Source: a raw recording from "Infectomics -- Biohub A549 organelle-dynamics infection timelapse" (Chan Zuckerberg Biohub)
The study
Live A549 human lung adenocarcinoma cells carrying fluorescent reporters were filmed over time on Mantis, a combined label-free and light-sheet microscope, with or without dengue virus (MOI 5).

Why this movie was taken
It is one of six uninfected control fields from well C2, compared with 30 fields labelled dengue-infected; nobody chose it for what it shows. Left: fluorescence, green = SEC61B (endoplasmic reticulum), magenta = pAL40 (viral infection reporter). From general knowledge, not the record, such flavivirus sensors are anchored in the endoplasmic reticulum and move into the nucleus once cut by the viral protease. Right: label-free phase of the same field, one plane. 67 frames, 30 min apart, from 3 to 36 h after the other wells were infected (taking the archive's hours post perturbation as the first frame); 0.227 µm per pixel. Fluorescence is a projection that may not span the cells' whole depth, shown at fixed contrast with gamma 0.7; the brightest parts can saturate. Bleaching, drift and focus are uncorrected. Row C wells look unlike row D whatever their label, so an unrecorded treatment is possible. Fields of one well may overlap.

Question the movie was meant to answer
Without added virus, how do the cells, their endoplasmic reticulum and the reporter signal look and behave over this period?

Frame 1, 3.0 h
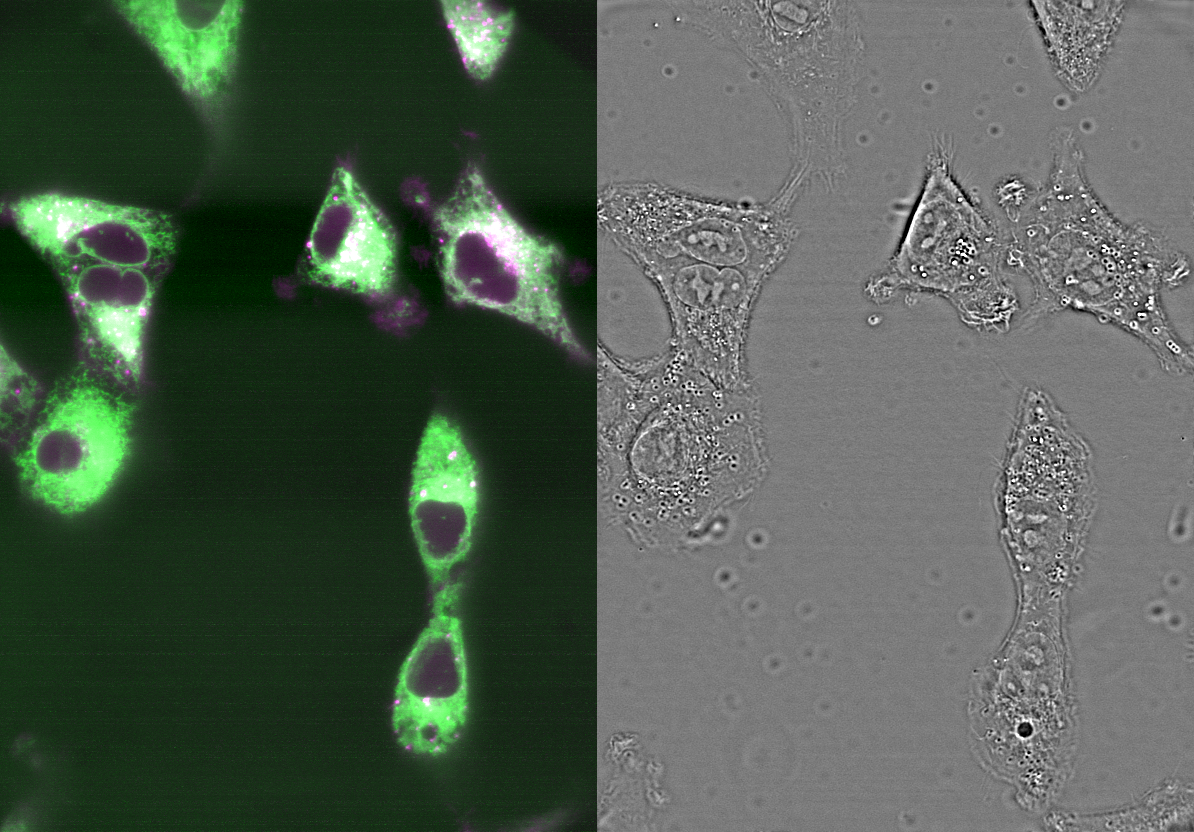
These are A549 cells, an alveolar-type lung cancer line, living at low density without added virus. SEC61B belongs to the translocon, through which new secretory and membrane proteins enter the endoplasmic reticulum, so its tag outlines the whole organelle: a ring at the nuclear envelope, dense membrane beside the nucleus, and a looser network toward the edge. Dengue is known to replicate on these membranes. The pAL40 sensor should stay outside the nucleus until viral protease cuts it, so this field tests how stable that baseline is while uninfected cells move, divide or become stressed.

At present the cells are attached and in interphase, with nucleoli visible in phase and the network continuous. The nuclei exclude SEC61B and hold only a faint, even pAL40 haze, giving no sign of sensor activation; the haze may be background or a little free reporter. pAL40 overlaps the reticulum to differing degrees between cells, probably reflecting expression, and also gathers in puncta that may be endosomes or lysosomes. It fills ruffled protrusions that contain little reticulum, so some reporter probably lies outside that organelle. Some nuclei are lobed, and one has envelope folds reaching inward. Two cells joined by a narrow waist may be recent daughters, though their division was not filmed.

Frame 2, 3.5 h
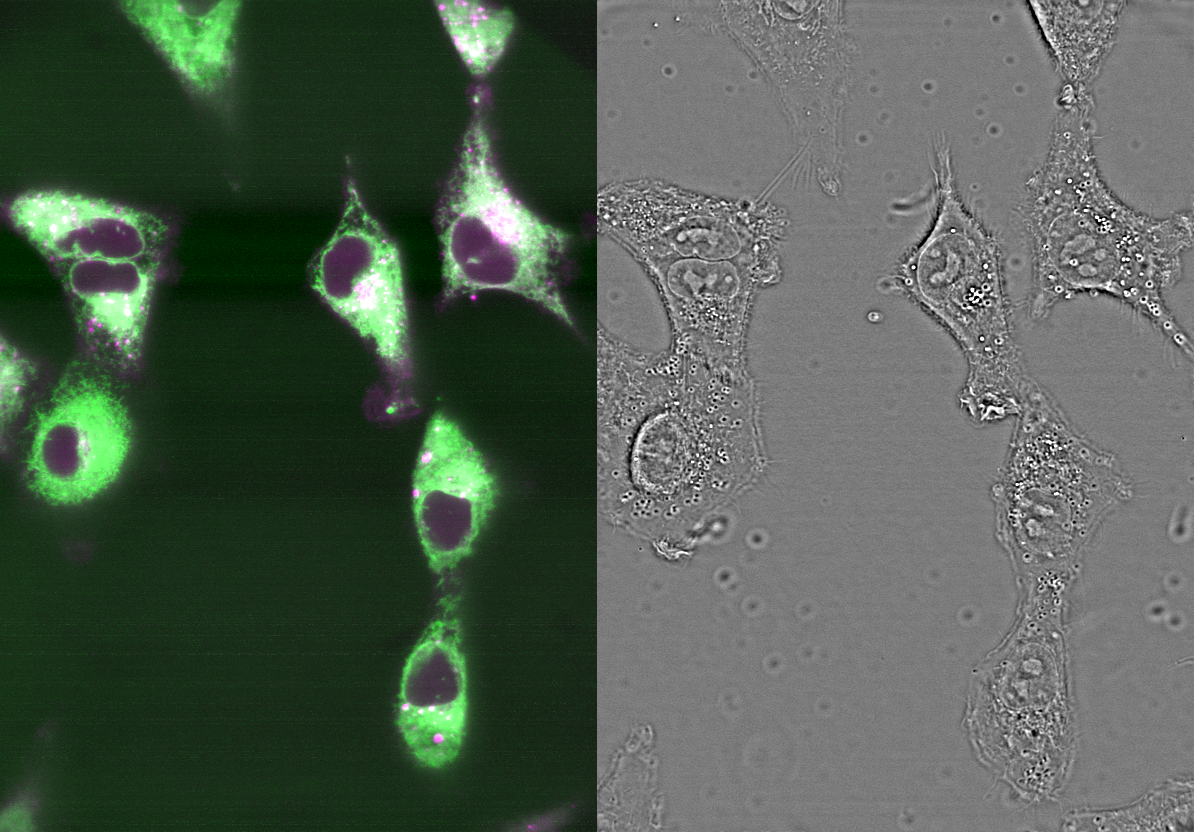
The central cell has polarised and is migrating, replacing several competing protrusions with one main axis. Its side ruffles are gone, while a single ruffled front has advanced to the tip of the elongated cell ahead. The nucleus has followed, and a thin rear tail is still attached by fine fibres. Actin-driven protrusion at the front and actomyosin pulling at the rear probably drive this. The endoplasmic reticulum stretches along with the cell, opening into a loose network in the tail, but largely stays out of the ruffle, where pAL40 is still faintly present.

The neighbour on its right has also dropped a side ruffle and stretched to meet the cell above, with reticulum entering that extension. In both cells pAL40 collects beside the nucleus among reticulum and vesicles, perhaps at the Golgi or lysosomes. The nuclei remain comparably dim, so reshaping over half an hour did not visibly move the sensor into them.

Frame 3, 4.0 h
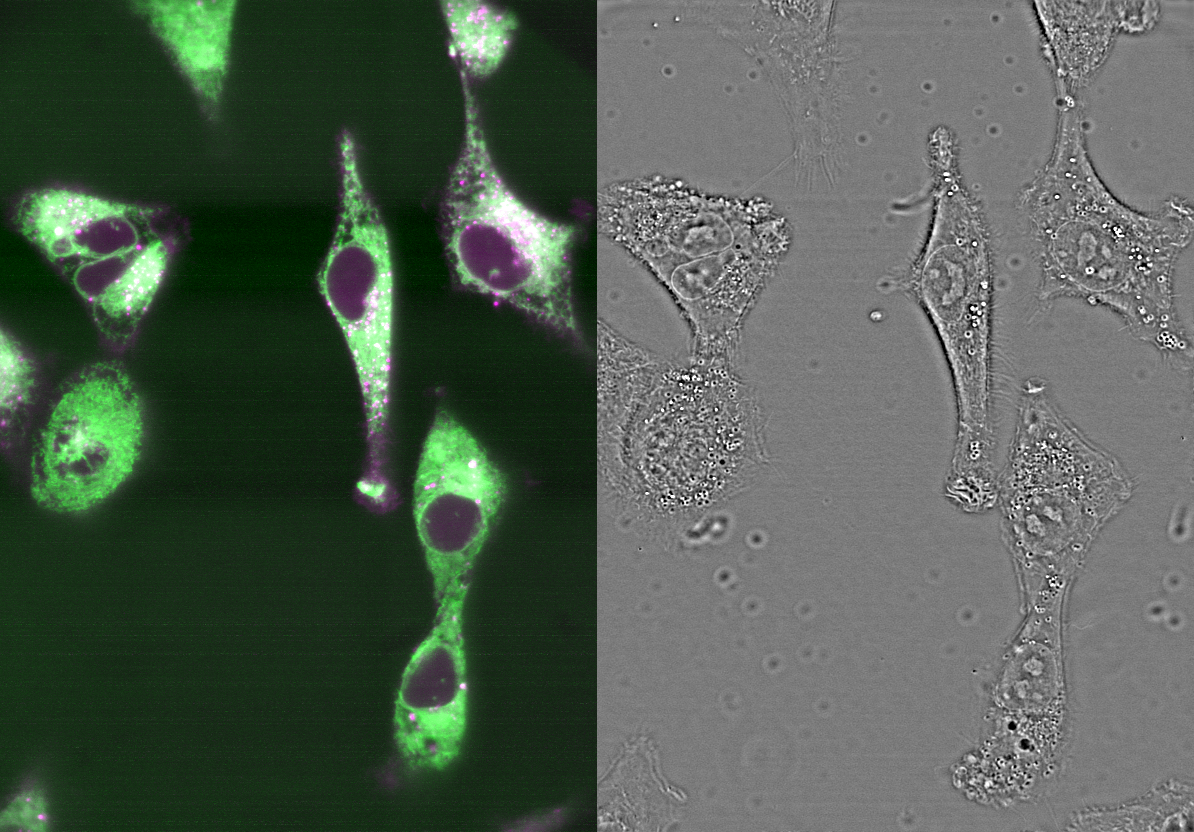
The round, reticulum-rich cell beside the paired nuclei has probably entered mitosis. Half an hour ago its nucleus was sharply outlined. Now the clear envelope rim is gone, and SEC61B strands radiate from a bright centre through the former nuclear space, with irregular dark areas between them that may be condensed chromosomes. This fits prometaphase after nuclear envelope breakdown, when envelope proteins disperse into the reticulum. pAL40 overlaps the bright centre, but with no intact nucleus this is not nuclear translocation. A deeply folded interphase nucleus remains possible.

The central cell has lengthened at both ends: its front has slid past the neighbour's tip while its tail has extended and thickened, weakening my earlier reading of simple directed migration. Its perinuclear pAL40 cluster has loosened into puncta along the front process, perhaps vesicles carried on microtubules. A SEC61B-bright patch has grown within the ruffle beyond a reticulum-poor neck, perhaps trapped reticulum or engulfed membrane.

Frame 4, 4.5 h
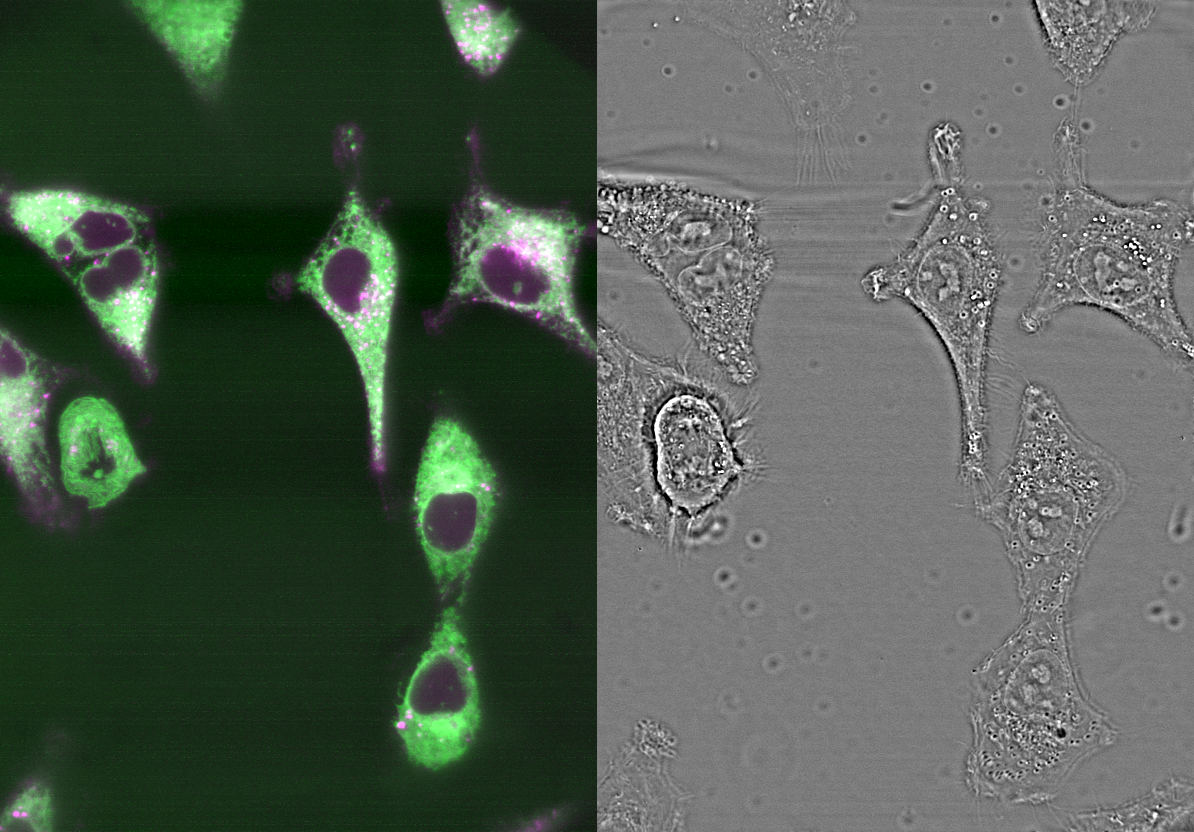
The round cell is in mitosis, replacing my caution about a folded nucleus. It has rounded up, leaving retraction fibres attached to the substrate and a refractile edge in phase. SEC61B now forms concentric layers around a reticulum-poor interior, where two pAL40 clusters flank a dark central band. This suggests late prometaphase or metaphase: a chromosome plate between poles where reporter-bearing vesicles have gathered, probably through microtubule motors. Clearing membrane from the spindle is known to help chromosomes segregate accurately.

The central cell has reversed its elongation. Its leading ruffle and the SEC61B patch are gone, leaving a fine thread, while a pAL40-containing, reticulum-poor protrusion has grown from its side. Its pAL40 puncta have regathered beside the nucleus, so their dispersal was reversible. The right neighbour has withdrawn its reticulum from the link above, leaving a thin pAL40-marked process. Interphase nuclei remain dim, so neither mitosis nor shape change has visibly mimicked sensor activation.

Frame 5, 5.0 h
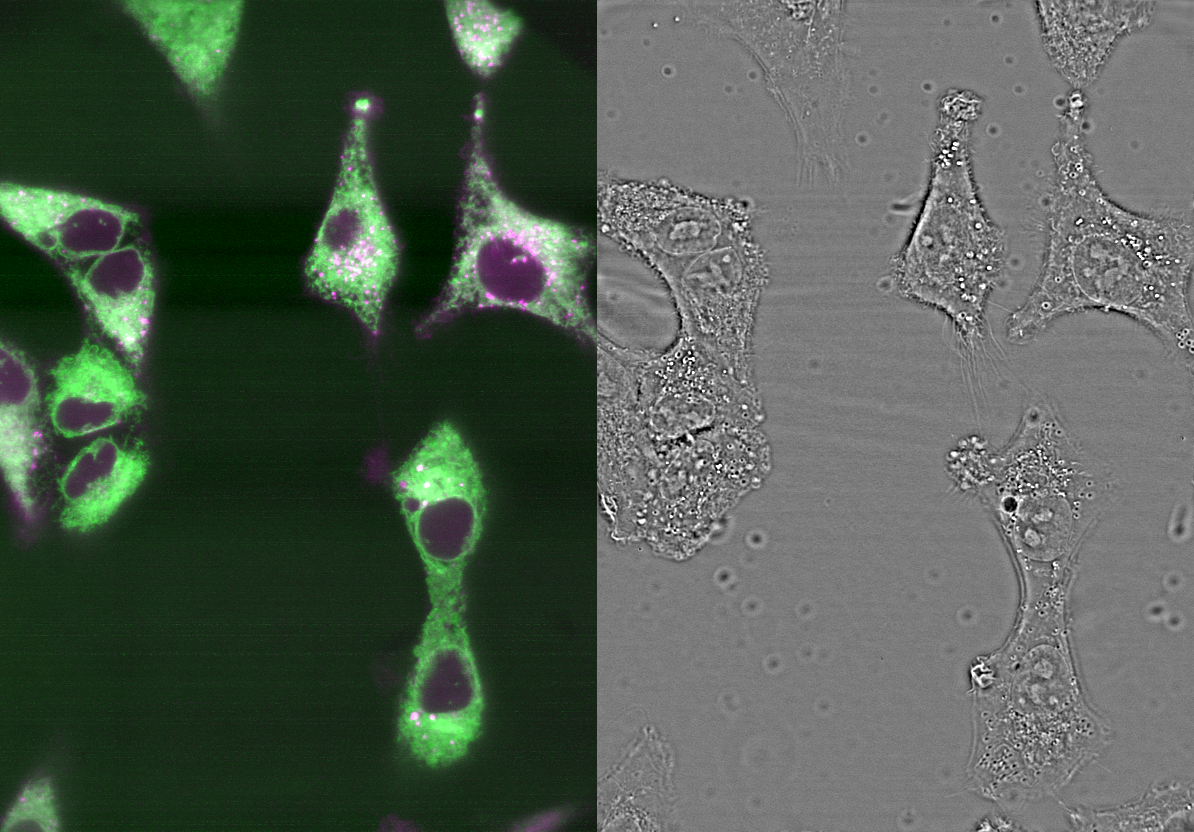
The mitotic cell has finished segregating its chromosomes and now forms two daughters. Each has a sealed-looking SEC61B rim around a nucleus that excludes reticulum, and phase shows a boundary between two already flattened cells. So anaphase, cleavage, envelope reassembly and early respreading all fit within 30 minutes. Reticulum is massed on the far side of each nucleus, and the nuclei are indented, as freshly reformed envelopes often are. The daughters lie roughly along the dark band I called the plate, so the spindle or daughters turned, or my pole assignment was wrong. Both nuclei show only the usual faint pAL40 haze, so envelope breakdown left no visible excess of sensor inside.

The central cell has reversed its polarity. The long process that led from 3.5 to 4.0 h has detached and been pulled in, leaving retraction fibres, while the opposite end, formerly the thin tail, has filled with reticulum and now carries a ruffle with a SEC61B-bright tip. Losing adhesion at one end probably let protrusion take over at the other. In the right neighbour, pAL40 puncta overlap one nuclear edge; these are probably vesicles above or below it, since the interior stays dim.

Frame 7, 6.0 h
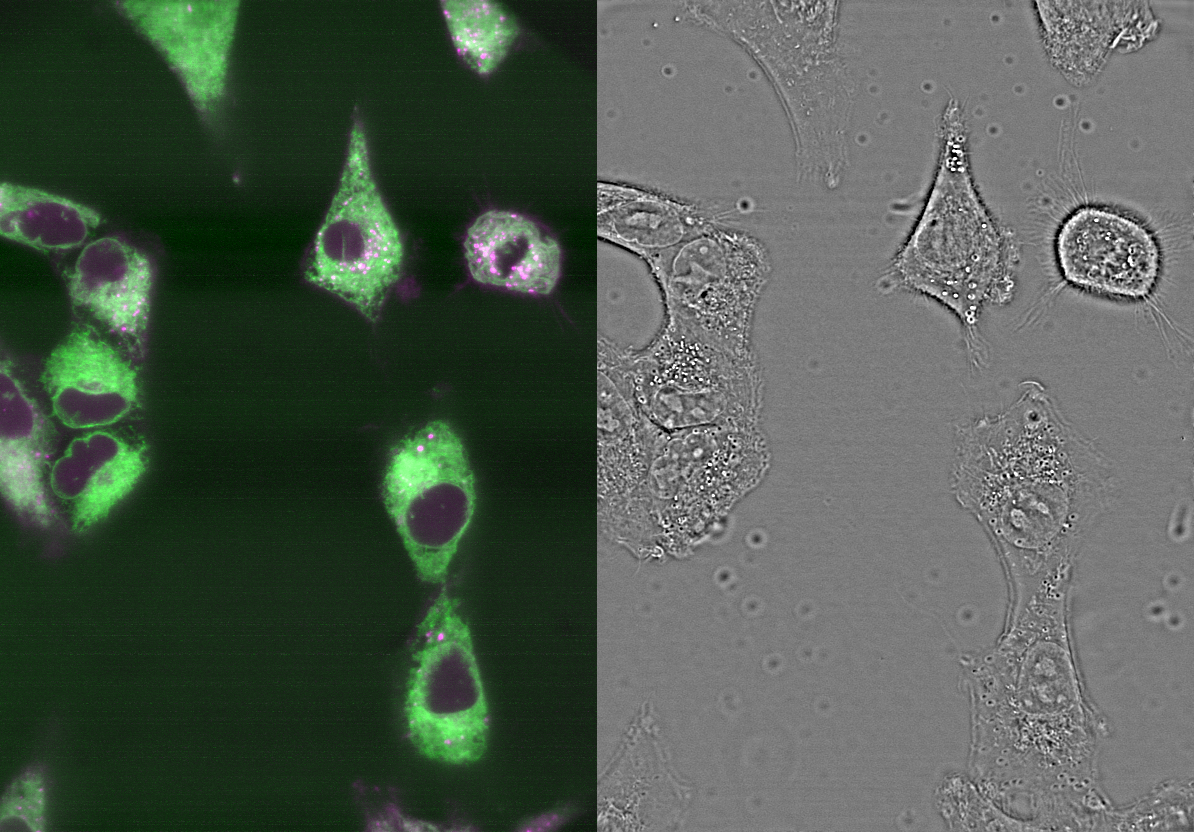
The right neighbour has entered mitosis. It was still spread with an intact nucleus at 5.5 h, so rounding and nuclear envelope breakdown took no more than 30 minutes. Phase shows a refractile body held by retraction fibres, and SEC61B lies in layers around an irregular reticulum-poor centre, probably chromosomes and spindle in prometaphase. pAL40 puncta cluster around that centre, while the reporter also marks fibres carrying little SEC61B, supporting a plasma-membrane pool. The centre looks darker than this cell's nucleus did, suggesting that part of the nuclear haze was soluble reporter, released at breakdown and excluded by chromatin. Its earlier puncta at the nuclear edge may have been vesicles in an envelope indentation, perhaps already preparing for division.

The lower pair has drawn its reticulum back to a fine strand at the waist. The daughters' nuclei have broadened but stay indented. The central cell has lost its front ruffle and SEC61B-bright tip, and a SEC61B line across its nucleus suggests a new envelope fold. Interphase nuclei remain dim.

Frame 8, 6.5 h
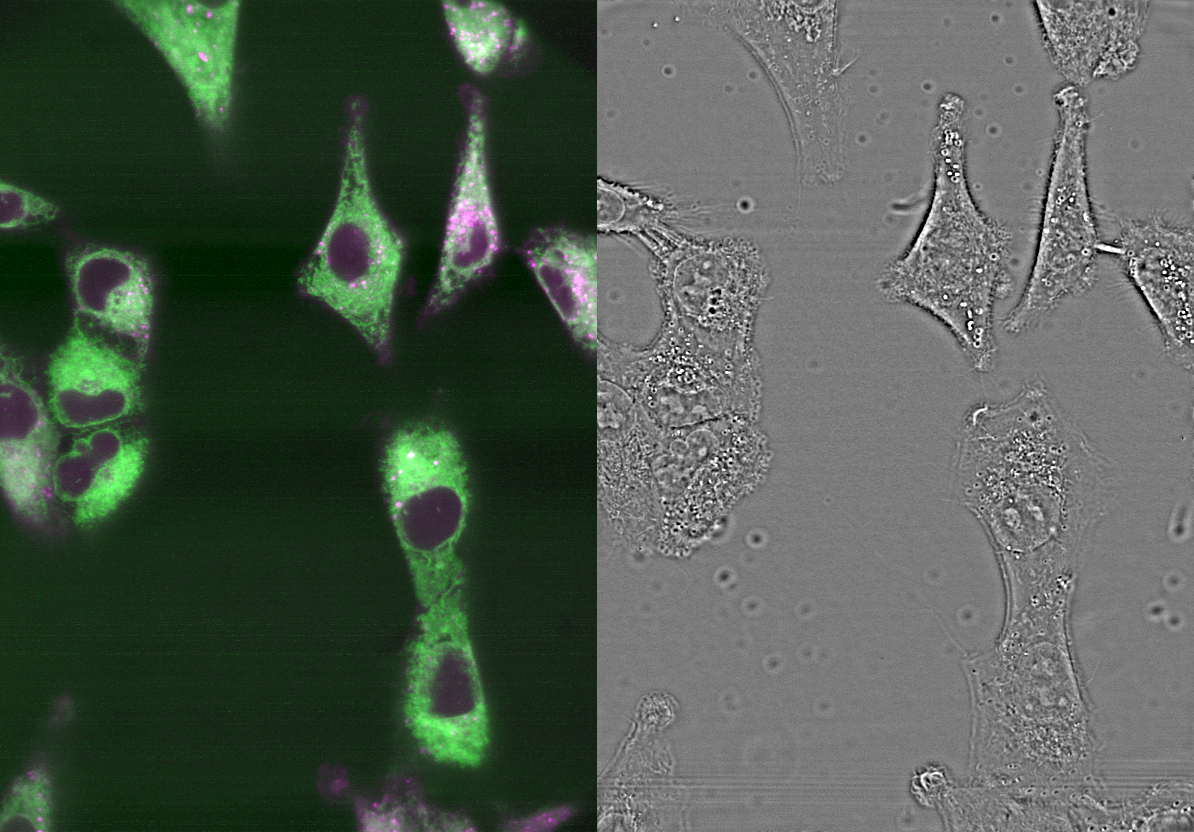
The right neighbour has completed division, and its daughters are already respreading, so chromosome segregation, cleavage and envelope reassembly again fit within 30 minutes. A thin strand carrying pAL40 and appearing bright in phase still joins them; this is probably the intercellular bridge, pulled straight as they move apart. SEC61B again rims each nucleus. In the right daughter, pAL40 puncta lie mainly on the side of the nucleus away from the bridge, as vesicles shared out with a spindle pole might. In the left daughter they crowd toward the cell's tapered tip, roughly at a right angle to the bridge, so partitioning with the poles is only a guess. The left daughter's nucleus looks slightly hazier, but surrounding puncta and a thick, narrow cell body could explain that; there is no clear nuclear accumulation.

The central cell's nuclear line has vanished, leaving a smooth oval, so any fold was transient. A reticulum-poor ruffle has returned at its tip. In the lower pair, reticulum has refilled the waist on both sides of a narrow dark seam, supporting two separate cells. The earlier daughters' nuclei remain indented.

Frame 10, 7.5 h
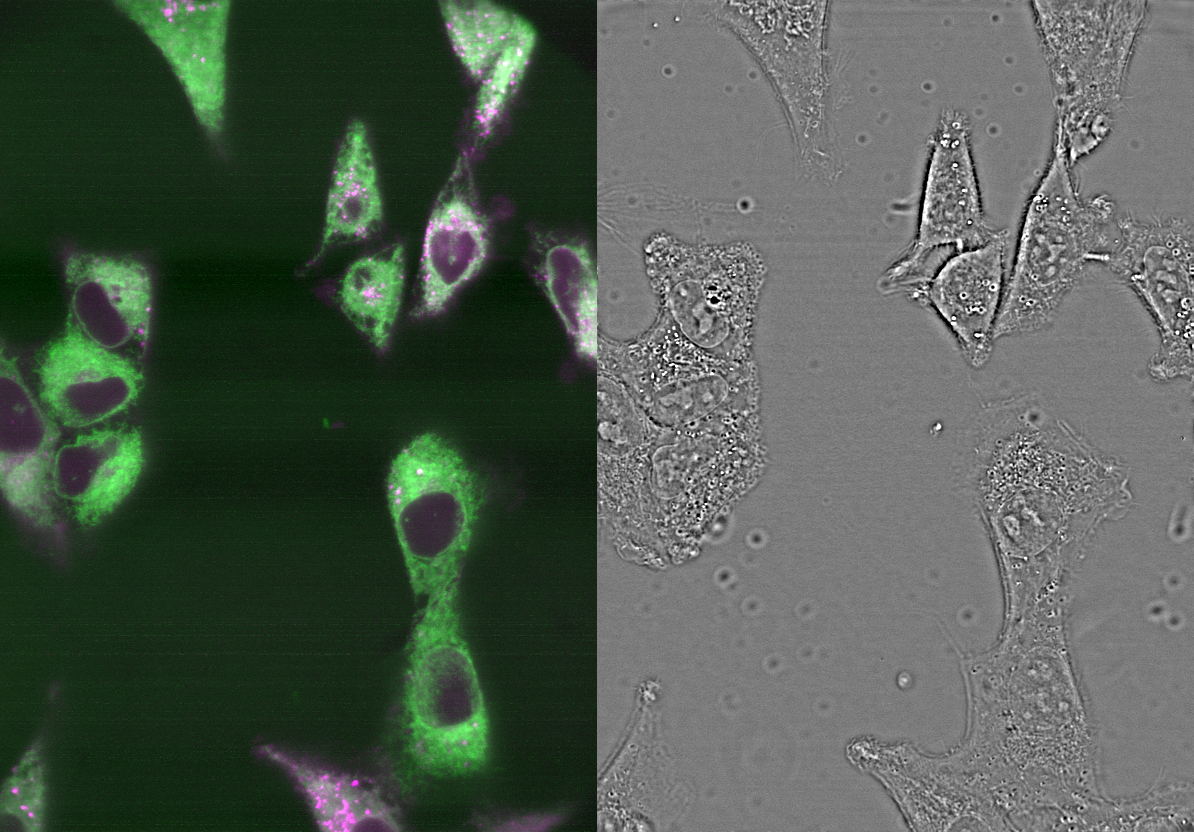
The central cell has divided, the third division filmed here. Still spread at 6.5 h, it had rounded up by 7.0 h, held by retraction fibres, with SEC61B ringing a small irregular centre that probably held chromosomes and spindle. By 7.5 h two tapered daughters were respreading. Their nuclei are small and unevenly bounded, so envelope reassembly and nuclear expansion are probably still under way. pAL40 puncta lie mainly on the side of each nucleus away from the sister, as in one daughter of the previous division, which fits but does not prove vesicle partitioning with the spindle poles. The line I called a fold at 6.0 h may have been an early premitotic indentation, though it vanished before rounding.

The right neighbour's daughters remain linked by a phase-bright strand, so if it is the bridge, abscission lags cleavage by at least an hour. The left daughter's nucleus has broadened but contains SEC61B-marked strands, probably envelope folds; its haze is slightly stronger, without clear sensor accumulation. The first daughters' nuclei look smoother for now.

